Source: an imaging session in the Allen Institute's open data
# Strong stripes quiet most inhibitory neurons in a running mouse's visual cortex, and diagonal stripes quiet them more

In this patch of mouse visual cortex, the inhibitory population was most active when there was little to see. A grey screen or a barely visible pattern kept it busy, and four cells in five were less active for bold drifting stripes than for faint ones. More surprising, the cells agreed about angle. Of 498 inhibitory neurons, 420 were more active for horizontal and vertical stripes than for diagonal ones, and only 22 leaned the other way. Tilting a strong pattern by 45 degrees changed the population about three quarters as much as going from faint patterns to strong ones.

Beneath this shared behaviour lay differences by depth: cells near the surface that favoured an empty screen, mostly deeper cells that signalled very faint patterns, and a band deeper still that stayed active during slow motion and was shut down by fast.

## The circuit and the experiment

Inhibitory neurons of the primary visual cortex fall into a few families. Parvalbumin (PV) cells inhibit the cell bodies of excitatory neurons and follow local activity closely. Somatostatin (SST) cells inhibit dendrites and other inhibitory cells, and respond well to large patterns. VIP cells inhibit SST cells and are inhibited by them. Layer 1, just below the surface, has its own slow-acting inhibitory cells. Because the families inhibit each other, a stimulus that recruits one can silence others.

Here the calcium indicator jGCaMP8s was targeted to all inhibitory families in a male mouse about four and a half months old. Eight planes, 400 µm across and 36 to 316 µm deep, were imaged about 11 times a second for an hour. Cells recognised in two planes are counted once. The recording does not reveal a cell's family, so every such assignment below is a guess.

The mouse belonged to a learning study but had no task in this session. It watched 1,092 drifting gratings, each lasting 2 seconds and followed by 1 second of grey, with an occasional grating left out. Gratings moved in eight directions. In mixed-contrast blocks they drifted at one cycle per second (1 Hz) at 5 to 80% contrast. In all-80% blocks they drifted at 1 to 15 Hz. Each 14-minute block came twice, with six minutes of grey at the midpoint. The mouse ran 81% of the time, and its median speed was 42 cm/s, so this is a portrait of an active animal's cortex.

The logged stimulus times were 20 seconds early and have been shifted to match. Contrast, rate and direction labels were reconstructed from the protocol. The responses confirm how the gratings group, but which angles are horizontal and vertical rests on the protocol's usual order. Activity is given as ΔF/F, where 0.10 means 10% brighter than a cell's baseline.

## Strong gratings turn most inhibitory cells down

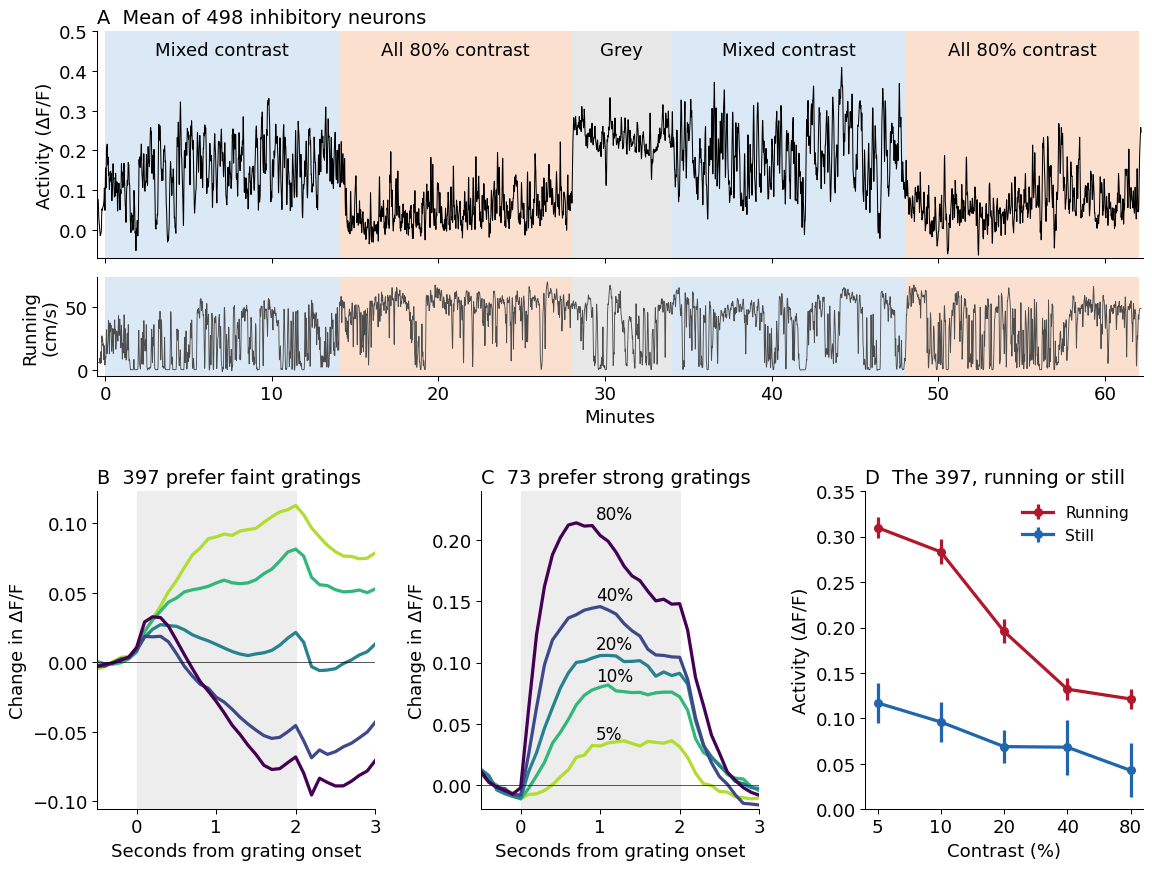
Mean activity was 0.23 during the long grey period, 0.15 and 0.19 in the mixed-contrast blocks, and only 0.06 and 0.07 in the all-80% blocks (panel A). Comparing only moments of fast running, 80% of cells were more active on grey than in both all-80% blocks. Those blocks also held faster motion, and for the slow 80% grating alone the share was 64%.

Single gratings showed the effect of contrast itself. With running and preceding activity allowed for, 397 cells (80%) were significantly less active at 40–80% contrast than at 5–10%, and 73 (15%) were more active (panels B and C, where shading marks the grating). The majority fell from 0.26 at 5% contrast to 0.14 at 80%. They rose for the first third of a second, as they did even when a grating was omitted, and a strong grating then pushed them below their starting level. Fast motion lowered activity further: 371 cells were less active at 8–15 Hz than at 1–2 Hz, and 59 were more active.

Contrast preferences repeated between the two halves of the session (correlation across cells 0.91), and shuffled trials yielded no significant cells. Subtracting the entire glow of the surrounding tissue, the neuropil, still left 372 cells preferring faint gratings. One observation does not fit: activity was low (0.04) in the brief grey period that opened the session, although the baseline is least reliable there.

Running enlarged the effect (panel D). During steady running the majority reached 0.30 for faint gratings and 0.13 for strong ones. In the few trials when the mouse stood still, they reached 0.11 and 0.06. Much of what a strong grating removes is therefore activity that comes with running.

Other work shows that VIP cells prefer low contrast and SST cells high contrast (Millman et al., 2020, eLife). But VIP cells are a minority, and they are unlikely to make up 80% of this sample. A survey of molecularly identified cells, using briefer gratings up to 60 degrees wide, found most families predominantly excited (Bugeon et al., 2022, Nature). One guess is that sustained gratings, which probably filled the screen here, suppress the whole local network. Mouse cortex behaves as a network in which inhibition stabilises strong recurrent excitation (Sanzeni et al., 2020, eLife), and in such networks excitatory and inhibitory cells can fall together. Less activity in inhibitory cells need not mean that excitatory cells, which were not recorded, were set free.

## Nearly the whole population favours horizontal and vertical

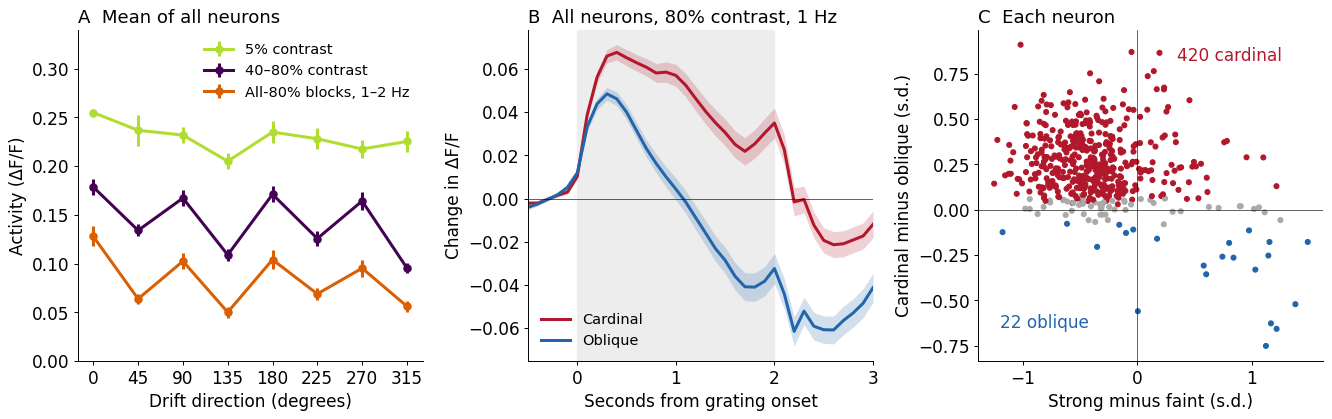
Plotted against direction, population activity forms a zigzag (panel A). It is high for the four cardinal directions, meaning horizontal or vertical stripes, and low for each oblique direction between them. At 80% contrast and 1 Hz in the mixed blocks, it averaged 0.17 for cardinal gratings and 0.11 for obliques. This gap of 0.06 compares with 0.08 between faint and strong gratings.

The zigzag could have arisen from two sets of ordinary cells, one tuned to vertical and one to horizontal. Instead, individual cells carried both preferences. In 370 cells (74%), horizontal and vertical stripes each gave more activity than either diagonal, an ordering expected by chance in one cell in six. The four-peaked pattern made up 56% of all repeatable variation with direction, against 30% for the familiar two-peaked preference for one orientation. The diagonals were not equal: 363 cells were least active on the 135–315 degree axis.

The bias needed a clear, fairly slow pattern. It was 0.01 at 5% contrast and 0.05 to 0.06 from 20% upward. It shrank to 0.03 at 4 Hz and vanished at 15 Hz, where activity may simply have reached its floor. It reached half its size in half a second and kept growing until the grating ended (panel B). Activity first rose during both kinds of grating, and obliques then pulled it down much further.

The bias appeared in all four blocks and at every depth, in 70 to 96% of cells. The mouse ran no faster for cardinal gratings, and 385 cells kept the bias during steady running alone. The neuropil shared it, but 370 cells kept it with the neuropil fully subtracted.

Mouse visual cortex is known to over-represent cardinal orientations, and mice discriminate them better (Wiesbrock et al., 2022, Frontiers in Cellular Neuroscience). An inhibitory cell that pools many excitatory neighbours could turn a surplus of cardinal-tuned cells into its own four-peaked curve. That would explain such broad agreement, though it sits awkwardly with the effect of contrast, where stronger input meant less activity. The edges of the screen are also horizontal and vertical, and eye movements were not measured here. A contribution from either remains possible.

## A small, mostly deep group goes the other way

The 73 cells that preferred strong gratings made up 22% of cells at 254 µm and below, and 10% of those above. Their number is uncertain, since only 44 kept the preference without neuropil correction. The 28 most strongly driven, at the right of panel C above, looked like conventional sensory neurons. They sat at baseline on grey, rose from 0.03 at 5% contrast to 0.24 at 80%, and reached half their peak in about 0.2 seconds. Fifteen of them, all at 172 µm or deeper, were still clearly excited at 15 Hz, when most of their neighbours were suppressed.

These 28 cells also stood outside the consensus on angle. As a group they had no cardinal bias, and they included 13 of the 22 cells that preferred obliques. They are good candidates for SST cells, which respond to large stimuli most strongly during running (Dipoppa et al., 2018, Neuron).

It is tempting to conclude that they silence the majority, and do so harder for diagonals. They are active at the right time, but the evidence is weak. Across repeats of one grating, with running allowed for, more activity in this group went with less in the majority (correlation −0.23), yet the sign reversed (+0.30) without neuropil correction. Only six kept a significant oblique preference without that correction. The group's average lacked the shared bias either way, and its role in producing that bias is a guess.

## Grey-screen cells tend to lie above faint-pattern cells

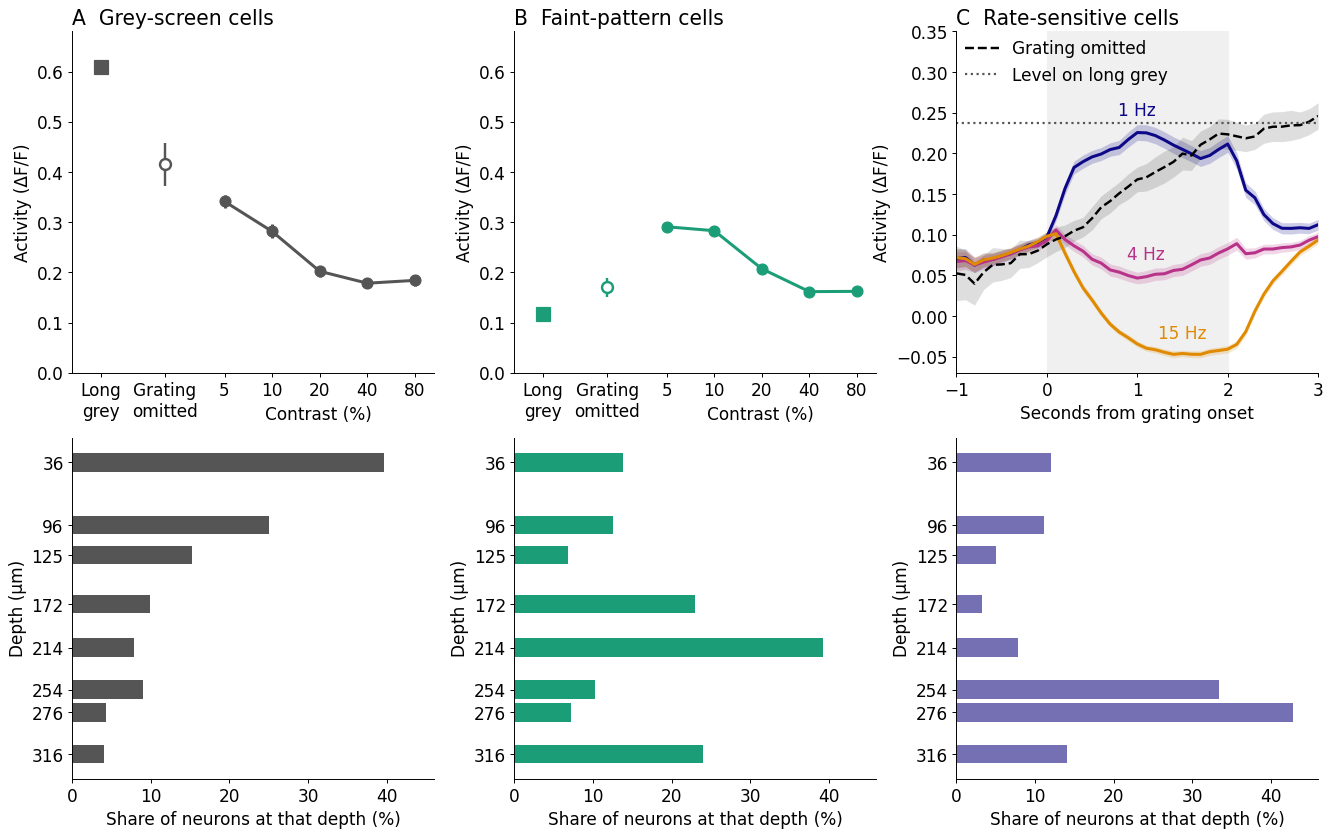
A cell may prefer faint gratings because they suppress it less or because they excite it. Both kinds were present, at the two ends of a continuum.

Sixty-nine cells were clearly more active on prolonged grey than during faint gratings, by at least half a standard deviation of their own activity (column A). They averaged 0.61 on grey, 0.34 at 5% contrast and 0.04 during the gratings of the all-80% blocks. Most of the drop at 5% was left over from earlier gratings, since they reached only 0.41 when a grating was omitted from the same blocks. They stayed high for the full six minutes of grey. They made up 40% of cells at 36 µm, 25% at 96 µm, and 7% from 172 µm down.

Another 88 cells showed the reverse by the same margin (column B). They averaged 0.12 on grey and 0.30 at 5% contrast, then fell back to 0.15 at 80%. The faintest grating in the experiment was already as effective as any. They were responding to the pattern itself: a 5% grating raised them by 0.13, while an omitted grating in the same blocks changed them by −0.01. They occurred at every depth but were commonest at 214 µm, where they made up about 40% of cells.

The two groups also differed in their relation to running. On grey, 35 grey-screen cells rose significantly with speed and none fell. Among faint-pattern cells, 16 rose and 32 fell. Yet during faint gratings those same faint-pattern cells were nearly twice as active when the mouse ran as in the few trials when it stood still (0.33 against 0.17). The effect of running on them depended on whether there was anything to see.

Depth suggests that many grey-screen cells are layer 1 neurons. In auditory cortex, such neurons are tightly controlled by SST cells (Abs et al., 2018, Neuron), and the same wiring would explain their fall with contrast. Faint-pattern cells resemble the VIP cells thought to amplify weak signals, but the match is imperfect. VIP cells usually rise with running, and those described by Millman and colleagues strongly preferred front-to-back motion. Among faint-pattern cells here, that direction was best for only about a quarter at 5% contrast, and for no more than chance at 10%.

## A deep band withstands slow motion and is shut down by fast

Eighty-six cells clearly rose during 1 Hz gratings and clearly fell during 15 Hz gratings of the same contrast (column C above). They were picked in the first all-80% block, and 83 repeated the pattern in the second. There their mean change ran from +0.11 at 1 Hz through −0.02 at 4 Hz to −0.12 at 15 Hz.

The rise began from a suppressed level, and when a grating was omitted these cells gained about 0.11 all the same. A 1 Hz grating did drive them at first, lifting them three times as far as an omission within half a second. But it brought them only to about their grey-screen level (0.21 against 0.24). What set them apart was that slow motion spared them. The same grating held the rest of the faint-preferring majority at 0.06, against 0.28 on grey.

These rate-sensitive cells were sharply concentrated. They made up 39% of cells at 254 and 276 µm, probably the lower part of layer 2/3, against 5% between 125 and 214 µm and 14% at 316 µm. Cells picked independently in the second block peaked in the same two planes. The pattern survived full neuropil subtraction and persisted during steady running. On grey, the cells of this band fluctuated together more than other cells in the same planes (mean correlation 0.08 against 0.03).

Fast gratings were plainly reaching the cortex, since they drove the small deep group described above. A plausible reading is that the cells of the band are PV cells tracking local excitatory neurons that prefer slow motion. At low rates that excitation would offset inhibition from the broadly responsive minority. At high rates it would fail while the inhibition continued.

## Suppression arrives quickly and lifts slowly

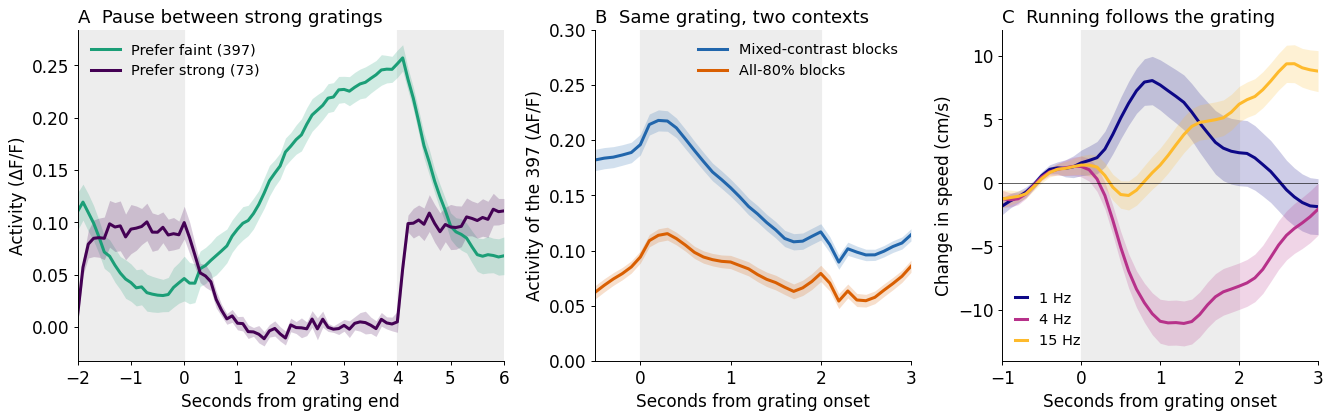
Omitted gratings left 13 four-second pauses in the all-80% blocks (panel A). The cells that preferred strong gratings fell halfway to rest within 0.35 seconds. The majority climbed from 0.04 to 0.25, took about 1.7 seconds to get halfway, and were still brightening when the next grating came. That grating brought them halfway down in 0.6 seconds. When the first all-80% block gave way to the long grey period, their fluorescence took about six seconds to recover.

The usual one-second gap is thus too short for recovery, and this changes what a grating appears to do. The 80%, 1 Hz grating occurred in both kinds of block (panel B). In the mixed blocks it significantly lowered 248 cells from their preceding level and raised 138. In the all-80% blocks it lowered 132 and raised 253. Most of the difference lay in the starting point, which for the majority was 0.19 in one context and 0.07 in the other. Whether one of these neurons counts as excited or suppressed depends on what the mouse has just seen.

Slow calcium clearance accounts for much of this memory. The contrast of earlier gratings left a trace in fluorescence for about nine seconds, but most of that trace disappeared from estimates of firing. In the pauses, estimated firing recovered halfway in about 0.9 seconds and levelled off after about two. That is still several times slower than its fall, so lingering inhibition or a gradual rebuilding of recurrent excitation probably contributes.

Rises at the end of a grating were mostly this release. Within half a second of a 15 Hz grating ending, 256 cells rose, whereas after a 1 Hz grating 66 rose and 258 fell. Few cells rebounded far above their grey-screen level. The clearest, at 276 µm, reached 0.69 after 15 Hz against 0.23 on grey.

The mouse reacted too (panel C). About a second into a strong 1 Hz grating it had sped up by 7 cm/s, and into a 4 Hz grating it had slowed by 10 cm/s. At 15 Hz it had barely changed pace by then, but gained 6 cm/s by the grating's end. This U-shaped pattern does not match the steady fall of neural activity with drift rate.

## A few unusual cells

Twelve faint-preferring cells were clearly excited by the fastest strong gratings. One at 316 µm gave 0.30 for a faint slow grating, 0.11 for a strong slow one and 0.51 for a strong 15 Hz one. It was silent on grey, so it probably receives visual drive that strong, slow patterns cancel by recruiting inhibition.

Fourteen mostly superficial cells surged at the start of the session, averaging 0.87 over the first 30 seconds of gratings against 0.18 later in that block. A smaller burst came with a bout of running four seconds earlier, but the main rise followed the first grating. It faded over about 90 seconds and ended as the mouse stopped running. Arousal and visual novelty could each explain this single event, which was noticed after the fact.

Eight further fluorescent structures, left out of all counts, produced waves lasting tens of seconds. Six lay on tube-shaped profiles and are probably cells of blood-vessel walls. On average the eight showed about a tenth of the neurons' contrast effect and no cardinal bias, which argues against screen light or blood flow as the source of either result.

## What this suggests

In this one running mouse, most inhibitory neurons of the upper visual cortex were active when visual input was weak, and strong patterns shifted activity to a small, deeper group. The shift took under a second, needed two seconds or more to undo, and went furthest for diagonal or fast stripes. The groups described here overlap and are defined by their responses alone. Molecular identification of the same cells would show whether they correspond to families, and rotating the screen would show whether the preference for horizontal and vertical belongs to the cortex or to the display.

